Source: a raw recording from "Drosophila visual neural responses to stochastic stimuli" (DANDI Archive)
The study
The authors alter ion channel expression in single cell types of the fly's motion-detection circuit and ask how the timing of excitatory and inhibitory inputs bears on the speed tuning of the direction-selective neurons T4 (light edges) and T5 (dark edges).

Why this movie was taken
It is one of many recordings, from a female that is, going by its label (T4T5_GC6f_Mi1), a genetic control: Mi1 driver, no manipulation. T4 and T5 express GCaMP6f, brighter when calcium rises, imaged by two-photon (930 nm) in the optic lobe of a living fly. Left: fluorescence, fixed contrast. Right: dF/F against each pixel's 25th percentile in this clip, -60.8% (black) to +445.7% (white), so no change is dark grey. The clip covers 0 to 59.69 s, raw frames 1-780 of 11199, four averaged per frame (about 0.31 s, using the stated 13 Hz). Scale and stimulus times are not recorded. Frames appear already motion-corrected; 62 raw frames were moved back, so black margins, jumps and edge signals may be artefacts. Horizontal stripes or uniform flicker are probably stray stimulus light. No structure is labelled.

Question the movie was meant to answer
How does T4 and T5 calcium behave over time during a visual-stimulus session in a control fly?

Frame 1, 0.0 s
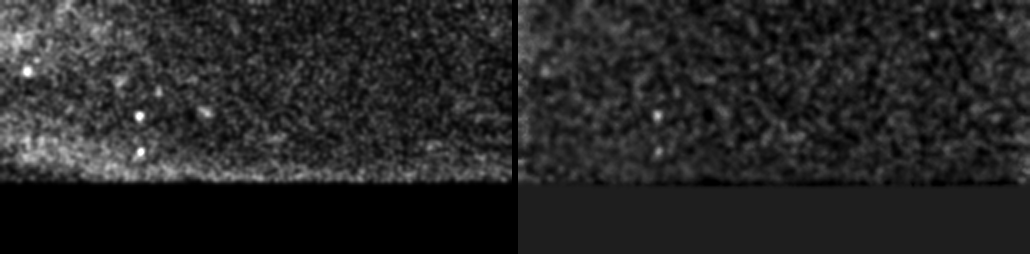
T4 and T5 are the fly's first strongly direction-selective motion neurons. T4 dendrites collect light-edge signals in the medulla and T5 dendrites dark-edge signals in the lobula; both send axons into four lobula plate layers, each preferring one direction of motion. From other work, a T4 cell compares excitation and inhibition arriving from neighbouring points in space with different delays, and Mi1 is one of its main fast excitatory inputs. Because this fly carries the Mi1 driver without a manipulation, Mi1 should have normal channel expression, so the recording gives a reference for how T4 and T5 calcium follows visual stimuli.

At the start, most of the labelled neuropil is near its low-calcium baseline: GCaMP6f is dim, and dF/F is mostly weak grain that photon noise could explain. Diffuse signal is strongest toward one end and along the lower tissue margin, probably from densely packed T4/T5 processes, though no layer can be assigned. Several compact spots stand out, perhaps axonal swellings. Two of them also exceed their own baselines, consistent with local calcium elevation, although slight movement of a bright spot could mimic this. The brightest spot near the end is only weakly raised, so abundant indicator or steady high calcium may explain its brightness. No coordinated response is evident yet.

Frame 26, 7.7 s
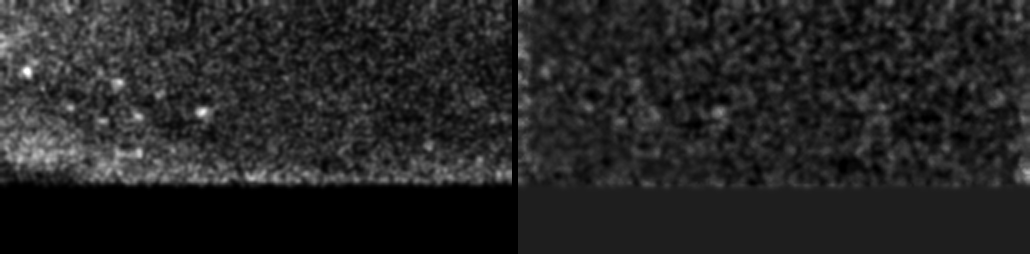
T4 and T5 still show no coordinated calcium response: the diffuse neuropil signal stays near baseline, and no band or patch of terminals rises together as would be expected if many cells with the same preferred direction were driven. Without stimulus times, this could reflect a blank period, an ineffective stimulus, or responses too small for this noise.

Only the compact spots vary, and probably not because of calcium. The two that were raised at the start fade and recover unevenly, while a neighbour further into the tissue fluctuates and ends brighter. At about 6.5 s nearly all of them, including the brightest, weaken or smear together, and several are back by 7.7 s, while the diffuse neuropil barely changes. Small structures slipping out of a thin two-photon plane as the brain moves would produce this, since diffuse tissue is much less sensitive to such shifts. This weakens the earlier suggestion of local calcium elevation, though independent activity in single swellings is not excluded.

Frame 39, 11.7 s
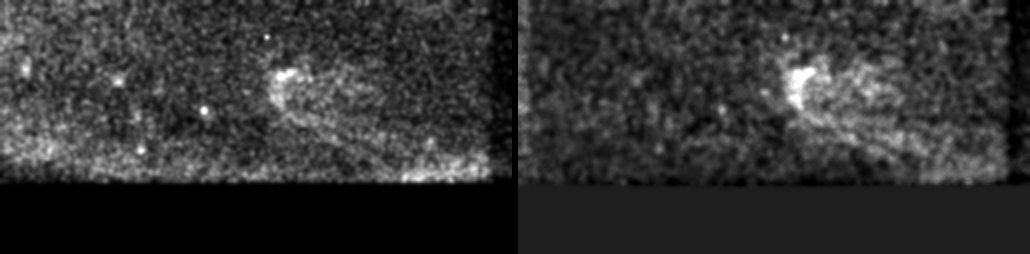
T4 cells are probably producing the first coordinated calcium rise, driven by a light edge. From about 9 s a faint, even brightening covers the field, adding similar amounts to dim and bright tissue. It is therefore stray stimulus light rather than calcium, and it suggests that the display is getting brighter. The neuropil shows nothing more through 11.1 s. At 11.4 s GCaMP6f brightens in a diffuse patch far from the densely labelled end; by 11.7 s a curved patch nearer that end reaches roughly the top of the dF/F scale, with weaker bands running to a bright foot at the far end of the tissue margin. These processes were resting at low calcium until now.

Motion correction shifted this frame sideways, but the compact spots stay sharp and in place, and a similar shift at 8.3 s revealed no such structure. Calcium entry is therefore likelier than tissue movement, though a local change in depth remains possible.

Neighbouring cells were probably driven together. T4 responds to light edges and T5 to dark ones (PMC5582866), so T4 should dominate while the display brightens, although the stimulus itself is not recorded. The dense end does not join.

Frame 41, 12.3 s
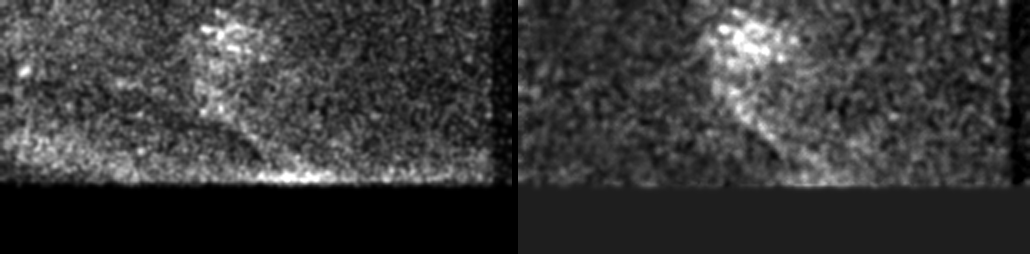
T4/T5 calcium activity is now travelling through the neuropil as a front. By 12.0 s the initially active patch is still bright, but new clumps have joined it on the side toward the densely labelled end. By 12.3 s those clumps dominate and the first patch has sunk close to baseline. An oblique band and its bright foot on the tissue margin have moved the same way, the foot by about 30% of the imaged length in 0.6 s. Processes behind the front dim within a few tenths of a second, roughly as fast as GCaMP6f permits after brief calcium entry.

T4/T5 arbors are arranged retinotopically, so a moving edge, probably, is exciting neighbouring columns in turn. Because the bands move, they more likely mark columns active together than fixed lobula plate layers. The stray stimulus light is still high after its rise, so a light edge acting through T4 fits best.

Compact spots held still to 12.0 s, arguing against tissue sliding sideways, but several fade at 12.3 s, so a depth shift may contribute. The dense end remains quiet.

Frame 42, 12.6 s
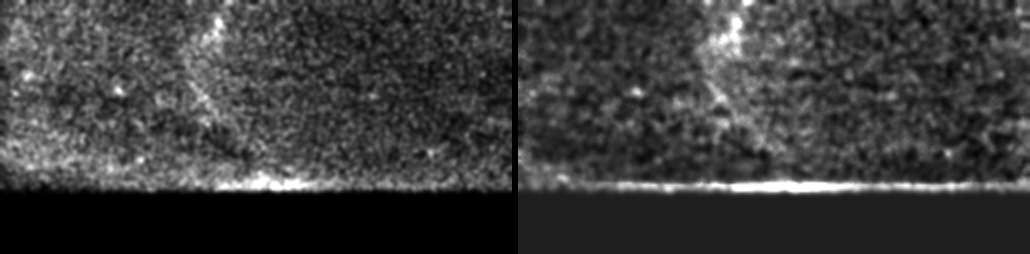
The calcium front keeps advancing through the T4/T5 neuropil toward the densely labelled end, now weaker and narrower away from the margin. The clumps that dominated at 12.3 s have mostly dimmed, leaving a smaller active group beside them. The oblique band is fainter, and its bright foot on the tissue margin has stepped the same way. Processes behind return to near baseline, so each site is active only briefly, as expected if a moving edge (probably) excites successive retinotopic columns. The weakening could mean fewer responsive or labelled processes here, or active ones leaving the imaging plane.

Several compact spots are sharp again. They have shifted together toward the margin and hardly at all along the front's path, so tissue sliding cannot explain its travel. Their return also suggests that any depth shift at 12.3 s has largely reversed, yet the front did not go back, which strengthens the case for calcium. The dF/F line along the entire margin comes from that shift; only the foot, visible in raw fluorescence, is likely activity. The dense end shows at most a slight rise.

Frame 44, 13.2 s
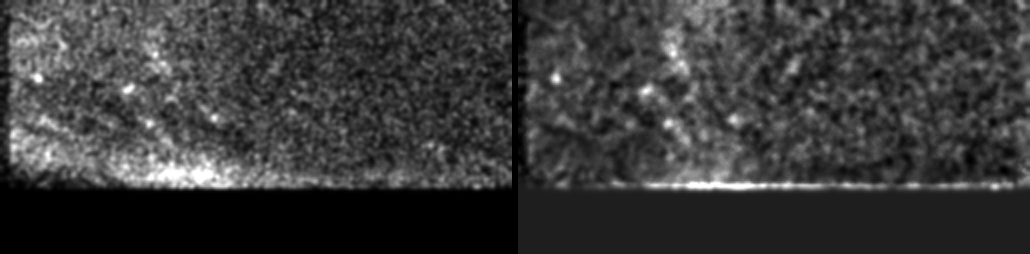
The calcium front is weakening inside the neuropil while still advancing there and along the tissue margin. The clumps active at 12.6 s return close to baseline by 12.9 s, and a short oblique streak nearer the densely labelled end becomes active. That streak barely moves by 13.2 s, whereas the foot on the margin keeps stepping toward the dense end. Between 12.9 and 13.2 s the compact spots hold position, so tissue sliding cannot explain the foot's last step. Sequential excitation of neighbouring columns, probably by a moving edge, still fits best, with fewer responsive processes in this plane.

Between 12.6 and 12.9 s, however, the spots shifted away from the margin. The foot's broader raw brightness may therefore partly be newly exposed tissue, and the spots' uneven brightening may reflect focus rather than calcium.

The dense end is also beginning to respond, though weakly. After allowance for stray stimulus light and tissue shift, its deeper part, away from the margin, is about 25% above its level before the wave by 13.2 s. Abundant resting indicator there makes such a rise look small in dF/F.

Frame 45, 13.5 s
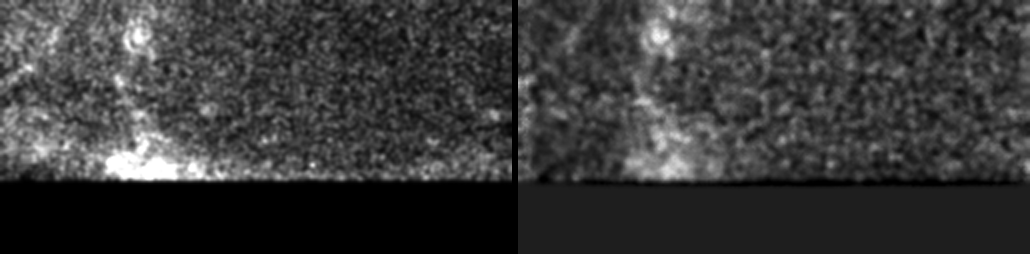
The T4/T5 calcium front is still moving toward the densely labelled end, and its strongest activity is now at the tissue margin. The bright foot there advances by several times the tissue's own slip: the compact spots move only slightly, toward the dense end and away from the margin. Calcium has therefore probably risen in the next group of columns while the previous group fell, as expected if a moving edge is still crossing their receptive fields.

The margin's edge line is gone, yet a broad dF/F rise remains around the foot and reaches into the neuropil. The slip could inflate it, but the rest of the margin moved too and shows no comparable rise, so local calcium entry is likelier.

Deeper in, the oblique streak gives way to a small ring-like structure at roughly the position expected from the slip, which could be the same processes at another depth. Several compact spots dim or blur, suggesting a focus change. Within the dense end, an oblique strand is now about 40% above its level before the wave, so at least some of its processes are active too.

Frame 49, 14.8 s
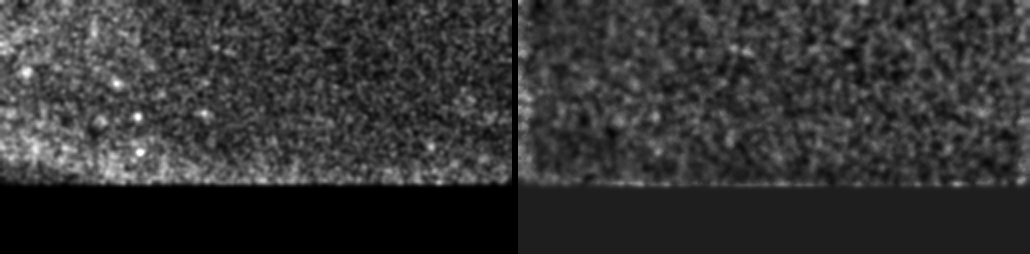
The T4/T5 calcium wave ends here: the front slows to a halt about a quarter of the imaged length from the densely labelled end, and the active processes then fade in place. At 13.8 s the ring-like structure and the neuropil above the marginal foot are at their strongest. The compact spots have slipped away from the dense end while the foot hardly moved, so it gained only a little ground relative to the tissue, much less than in earlier steps. By 14.5 s about a third of the foot's extra signal remains and by 14.8 s about a fifth, a decay compatible with GCaMP6f once calcium entry stops.

The dense end's oblique strand stays raised to 14.2 s and then falls, so this end joined the wave weakly rather than remaining silent. The stray stimulus light has levelled off by about 14 s, so the probable light edge may already have crossed the display.

At 14.8 s the compact spots are sharp near their earlier positions while the local activity has almost gone, so the wave was not a lasting change of plane. A transient depth shift could still have reshaped the ring. Brief dF/F rises at displaced spots are probably movement.

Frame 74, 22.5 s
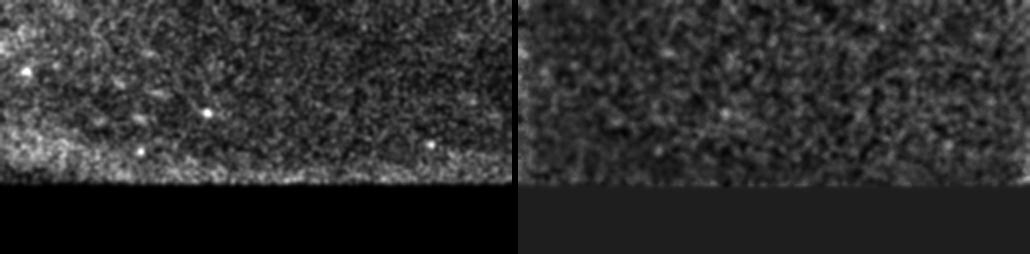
T4/T5 cells stay at rest after the wave: no patch, band or marginal foot brightens again in any frame, and the densely labelled end has settled too. The whole field nevertheless stays evenly brighter than before the wave until about 20 s, then begins to dim from about 21 s. Because dim and bright tissue gain the same amount, this is stray stimulus light rather than sustained calcium. A bright display alone therefore does not hold these cells active, as expected of neurons that respond to moving edges; adaptation remains possible.

Compact spots reveal a marked tissue movement. By 16.0 s they are displaced together away from the dense end, producing matching dF/F rises; by 18.5 s most have disappeared while diffuse signal persists, and by 20.0 s several are back in place. This fits brain movement through the focal plane. It exposes no bright clumps or travelling front, which further supports calcium as the cause of the earlier wave.

By 22.5 s one deeper spot is brighter than at 14.8 s while two neighbours are dimmer. With only a weak dF/F rise in the brighter one, uneven refocusing is likelier than local calcium entry.

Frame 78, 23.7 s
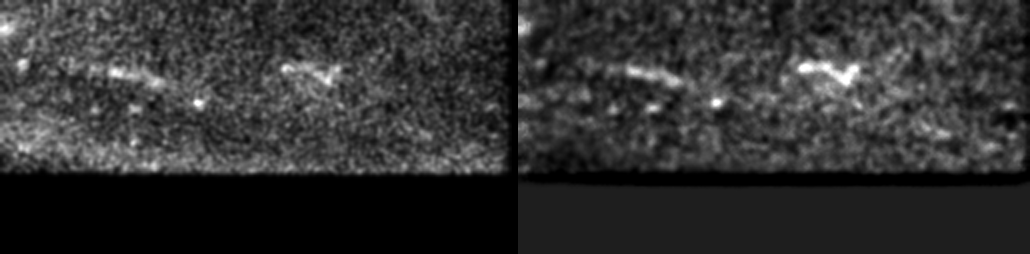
T4/T5 processes are probably starting a second calcium response, this time as the display darkens. The stray stimulus light has been falling since about 21 s, so a dark edge acting mainly through T5 is the likely drive (PMC5582866). No local rise appears through 23.1 s. A faint streak then appears mid-neuropil at 23.4 s, and by 23.7 s a sharp, kinked process nearby reaches about the top of the dF/F scale. A second oblique strand brightens closer to the densely labelled end, where dim spots lay before. It could be a neurite, perhaps an axon, gaining calcium. No bright foot forms on the tissue margin, unlike in the first wave, so different processes are probably responding.

The brain also slips, mainly away from the margin and slightly toward the dense end, mostly by 23.4 s. The mid-neuropil signal then moves several times farther than the compact spots, so sideways sliding alone cannot explain it. However, spots dim, sharpen or vanish unevenly, so a depth change may have brought different processes into focus. The dark margin in dF/F reflects the slip. The diffuse dense end does not clearly respond yet.

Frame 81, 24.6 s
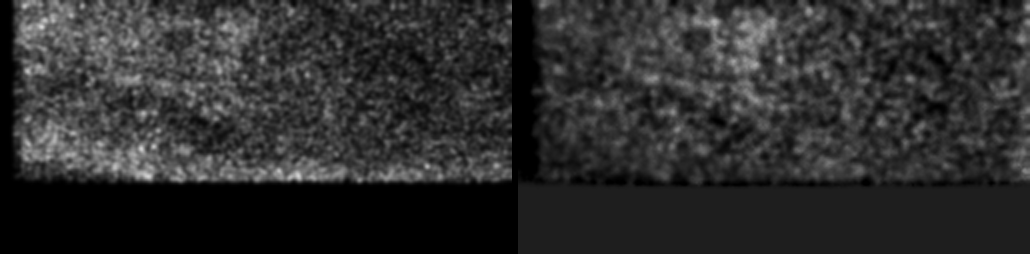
The second T4/T5 response is now travelling toward the densely labelled end, although the brain is carrying much of it out of focus. The kinked process, near the top of the dF/F scale at 23.7 s, gives way by 24.0 s to a faint diffuse patch. By 24.3 s the centre of the broad rise has moved about a sixth of the imaged length toward the dense end, then little farther by 24.6 s, while the tissue slips far less. Processes where the response began have meanwhile fallen. This is the first wave's direction, so an edge is probably crossing the same columns the same way, but a dark one.

The oblique strand blurs by 24.0 s and is only a trace by 24.3 s, and the compact spots fade or smear until almost none is left at 24.6 s. Spots that took no part in the response vanish too, so defocus hides its fine structure. The strand and kinked process seen together at 23.7 s may therefore have depended partly on depth.

The dense end's oblique strand rises by about 30% at 24.6 s, a weak response rather than none.

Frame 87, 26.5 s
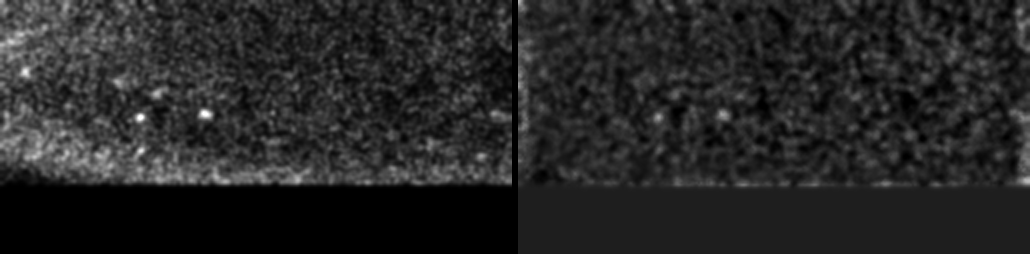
T4/T5 calcium is settling back to baseline, ending a second response that lasted about 2 s, shorter than the first. At 24.9 s the compact spots snap back into focus, yet the broad rise in the neuropil persists, now closer to the densely labelled end than at 24.0 s. Columns far from that end peaked at 23.7 s and those nearer it at 24.6 to 24.9 s. Defocus alone would not produce that order, which supports a front moving as the first one did. The kinked process and oblique strand do not reappear with the spots, so they have probably dimmed or still lie at another depth.

The rise fades over 25.2 to 25.8 s. Much of the even part of this fall is stray stimulus light going down as the display darkens, but the local excess disappears as well, so calcium has really dropped. The tissue margin gave only a trace of signal, so the processes that lit it in the first wave were scarcely driven. They may be T4 dendrites, which should ignore a dark edge.

The displaced spots' strong dF/F at 24.9 s reflects movement. Two spots are weakly raised at 26.5 s while a neighbour vanishes, suggesting uneven focus.

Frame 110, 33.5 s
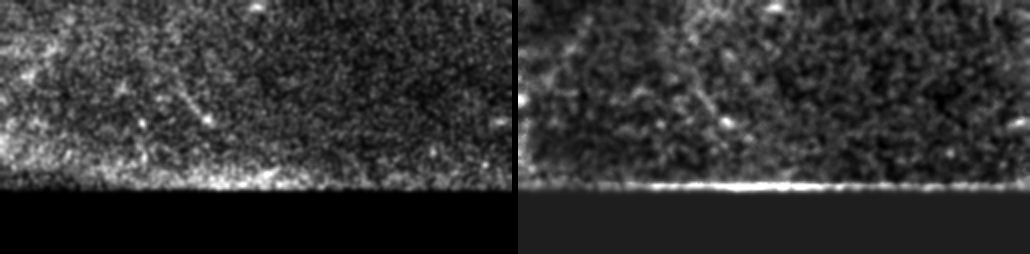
T4/T5 neuropil rests near its calcium baseline until about 32.0 s, then mounts a third response, which begins beside the densely labelled end. At 32.3 s elongated processes deep in the neuropil, opposite the tissue margin, brighten strongly, with a curved strand running toward the margin. By 32.6 s a bright foot forms on the margin below them, and by 33.5 s it has moved about a fifth of the imaged length away from the dense end while the deep processes dim. The compact spots shift far less, so columns are being excited in the opposite order to the first wave, probably by an edge moving the other way. Stray stimulus light begins to rise again at about this time, suggesting another light edge and mainly T4.

An oblique neurite also lights up, ending at a compact spot, which supports the guess that this spot is a swelling on a process; focus could equally have revealed it. The dense end joins late and weakly: its oblique strand is nearly 40% above baseline at 33.5 s. The long dF/F line on the margin is mostly an edge effect, but the foot is also locally bright in raw fluorescence.

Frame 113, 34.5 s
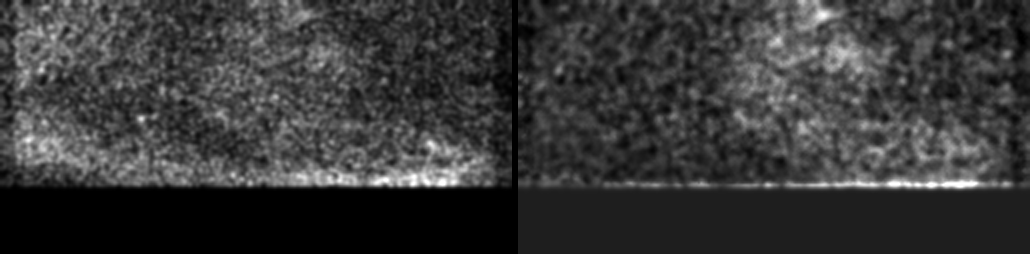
T4/T5 calcium activity keeps travelling away from the densely labelled end, opposite to the first wave. The foot on the tissue margin advances at every step, with its largest jump between 34.2 and 34.5 s, and calcium falls behind it. The compact spots drift slightly toward the dense end until 34.2 s and then roughly return, so tissue slip cannot explain the foot's travel.

Deeper in, a spot brightens strongly by 33.8 s and a branched process joins beside it by 34.2 s; both then weaken as a broad dF/F rise spreads farther from the dense end. Successive retinotopic columns are probably being excited by an edge moving the other way. The display is still brightening, so this is probably T4 again. From other work, opposite directions drive different T4 subtypes, but each column holds all four (PMC5582866), so the same margin can light up for both.

Most compact spots blur at 34.5 s, so defocus may broaden the front and exaggerate its last step. The oblique neurite vanishes, but its end spot returns at 34.2 s, suggesting uneven focus. The dense end's oblique strand peaks here, about 40% above baseline, after the front has already moved on, so it may belong to a different compartment.

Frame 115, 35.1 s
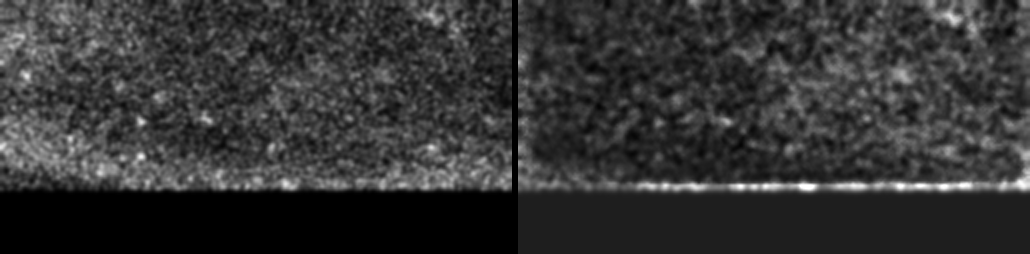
The third T4/T5 response is fading as its calcium front reaches the end of the imaged neuropil farthest from the densely labelled end. At 34.8 s the foot on the tissue margin extends to that limit, but the compact spots slip the same way, so part of this step is movement. By 35.1 s the foot has lost about half its extra signal, is no longer distinct in raw fluorescence, and the broad dF/F rise behind it has weakened. The spots are back in place and several are sharp, so the fall is probably real calcium decay rather than defocus. A moving edge is probably leaving the receptive fields sampled here; the stray stimulus light has stopped rising, as expected once a light edge has crossed the display.

Deeper in, a thin oblique process brightens at 34.8 s and is gone 0.3 s later; brief activity or a change in depth would both fit. By 35.1 s a patch farther from the dense end is locally raised, in raw fluorescence too, so the last columns may still be responding. The dense end has returned to baseline, and the long line on the margin is mostly an edge effect.

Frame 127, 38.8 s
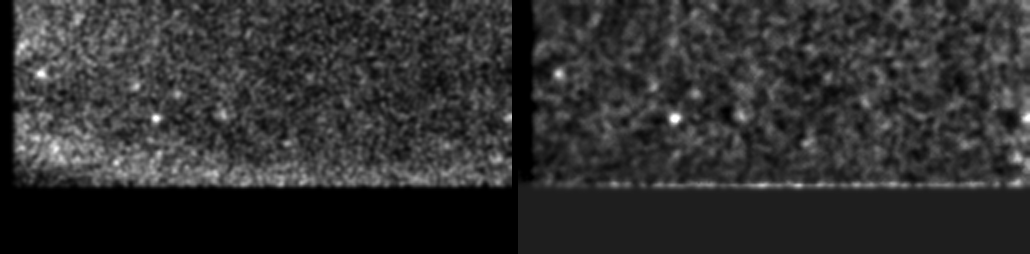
T4/T5 neuropil has returned to its calcium baseline, ending the third response. The diffuse dF/F rise and the late patch far from the densely labelled end are gone by 35.7 s. Defocus may hasten that step, because the compact spots blur too, but several are sharp from 36.3 to 37.5 s and no local activity returns, so GCaMP6f has really decayed. The response spanned about 3 s, like the first wave, and no front follows in any frame. An even extra brightness remains over the field, equal in dim and bright tissue, so it is stray light from a display left bright rather than calcium. The cells, which respond to motion, probably lack drive until the next edge.

At 38.8 s the spots have shifted together away from the dense end. Their strong dF/F, some with dark gaps where they used to lie, therefore reflects movement rather than calcium entry. One spot near the margin disappears meanwhile, and another at the dense end changes shape, so depth has probably changed slightly as well.

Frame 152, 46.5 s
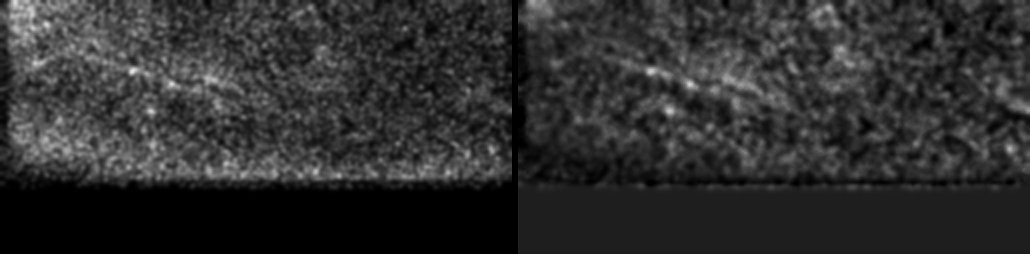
A fourth T4/T5 response is beginning, as the display darkens. The neuropil shows no front or local rise through 45.5 s, while stray stimulus light starts to fall at about 45 s, so a dark edge acting mainly through T5 is likely. At 46.2 s a faint patch appears between the densely labelled end and mid-neuropil. By 46.5 s a thin, beaded neurite runs obliquely from near the dense end into mid-neuropil, with a weak diffuse dF/F rise around its far part and a fainter clump deeper in. The tissue margin gives no foot, as in the earlier darkening response, whose oblique strand had a similar course; both strands may be T5 axons. Responses have recurred every 9 to 14 s, each during a change in stimulus light, so a repeating sequence of light and dark edges is plausible.

Focus offers another explanation. Many compact spots fade at 41.2 s, partly return at 42.5 s and are mostly weak again by 44.0 to 45.2 s, so a resting neurite could have come into view. The tissue has also slipped away from the margin, darkening dF/F there. Two beads lie close to earlier compact spots, supporting the idea that some spots are swellings on neurites. The dense end brightens only weakly.

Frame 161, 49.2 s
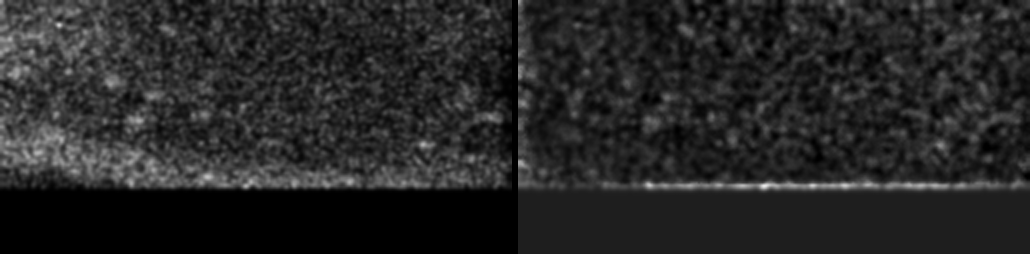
The fourth T4/T5 response is brief and travels away from the densely labelled end, as the third did. By 46.8 s the deeper clump is brighter and lies farther from that end, within a broad, weak dF/F rise. At 47.1 s the clump has sunk and a new bright one stands deep in the neuropil near the far end, reaching close to the top of the dF/F scale. By 47.4 s only a faint patch remains there, and by 48.0 s no local activity is left. The compact spots slip slightly the opposite way between 46.5 and 47.4 s, so sideways movement cannot explain this travel. No marginal foot accompanies it, and stray light keeps falling until about 49 s, so a dark edge crossing T5 receptive fields fits.

The beaded neurite disappears by 46.8 s, partly through defocus because spots blur too. Sharp spots return by 47.4 s in nearly the same arrangement as its beads, without the thin links between them. This strengthens the idea that some spots are swellings on neurites whose thin segments show mainly when calcium is high, although a small depth difference remains possible.

From 48.0 to 49.2 s the neuropil rests; weak spot changes fit slip and refocusing.

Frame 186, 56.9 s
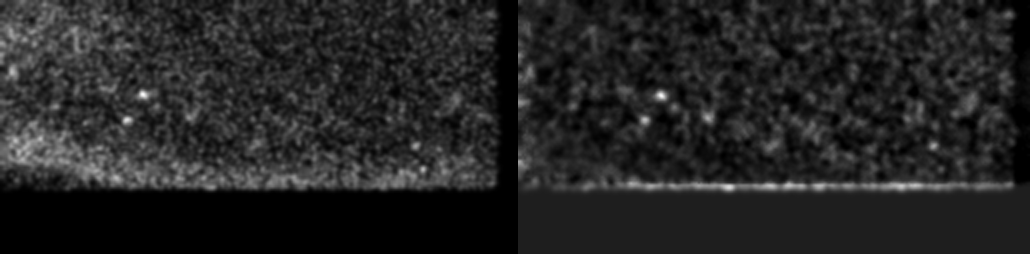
T4/T5 neuropil stays at its calcium baseline after the fourth response: no front, marginal foot or group of neurites brightens in these samples, and the densely labelled end remains quiet. A response lasting 3 s, like the first and third, would have been caught, though one lasting under about a second could fall between samples. The cells probably lack effective motion again, and the low, steady signal between responses suggests that little calcium lingers in them.

Two neighbouring compact spots near the dense end sharpen in place between 55.7 and 56.9 s, and the deeper one rises clearly in dF/F. Local calcium entry in one swelling is possible, but both spots were blurred or missing at 54.5 s, so refocusing is likelier. A faint patch at the opposite end appears at 51.7, 52.9, 55.7 and 56.9 s, when the tissue has slipped toward the dense end, and is indistinct at 50.5 and 54.5 s. It is probably a resting structure moving in and out of focus rather than a fifth response starting.

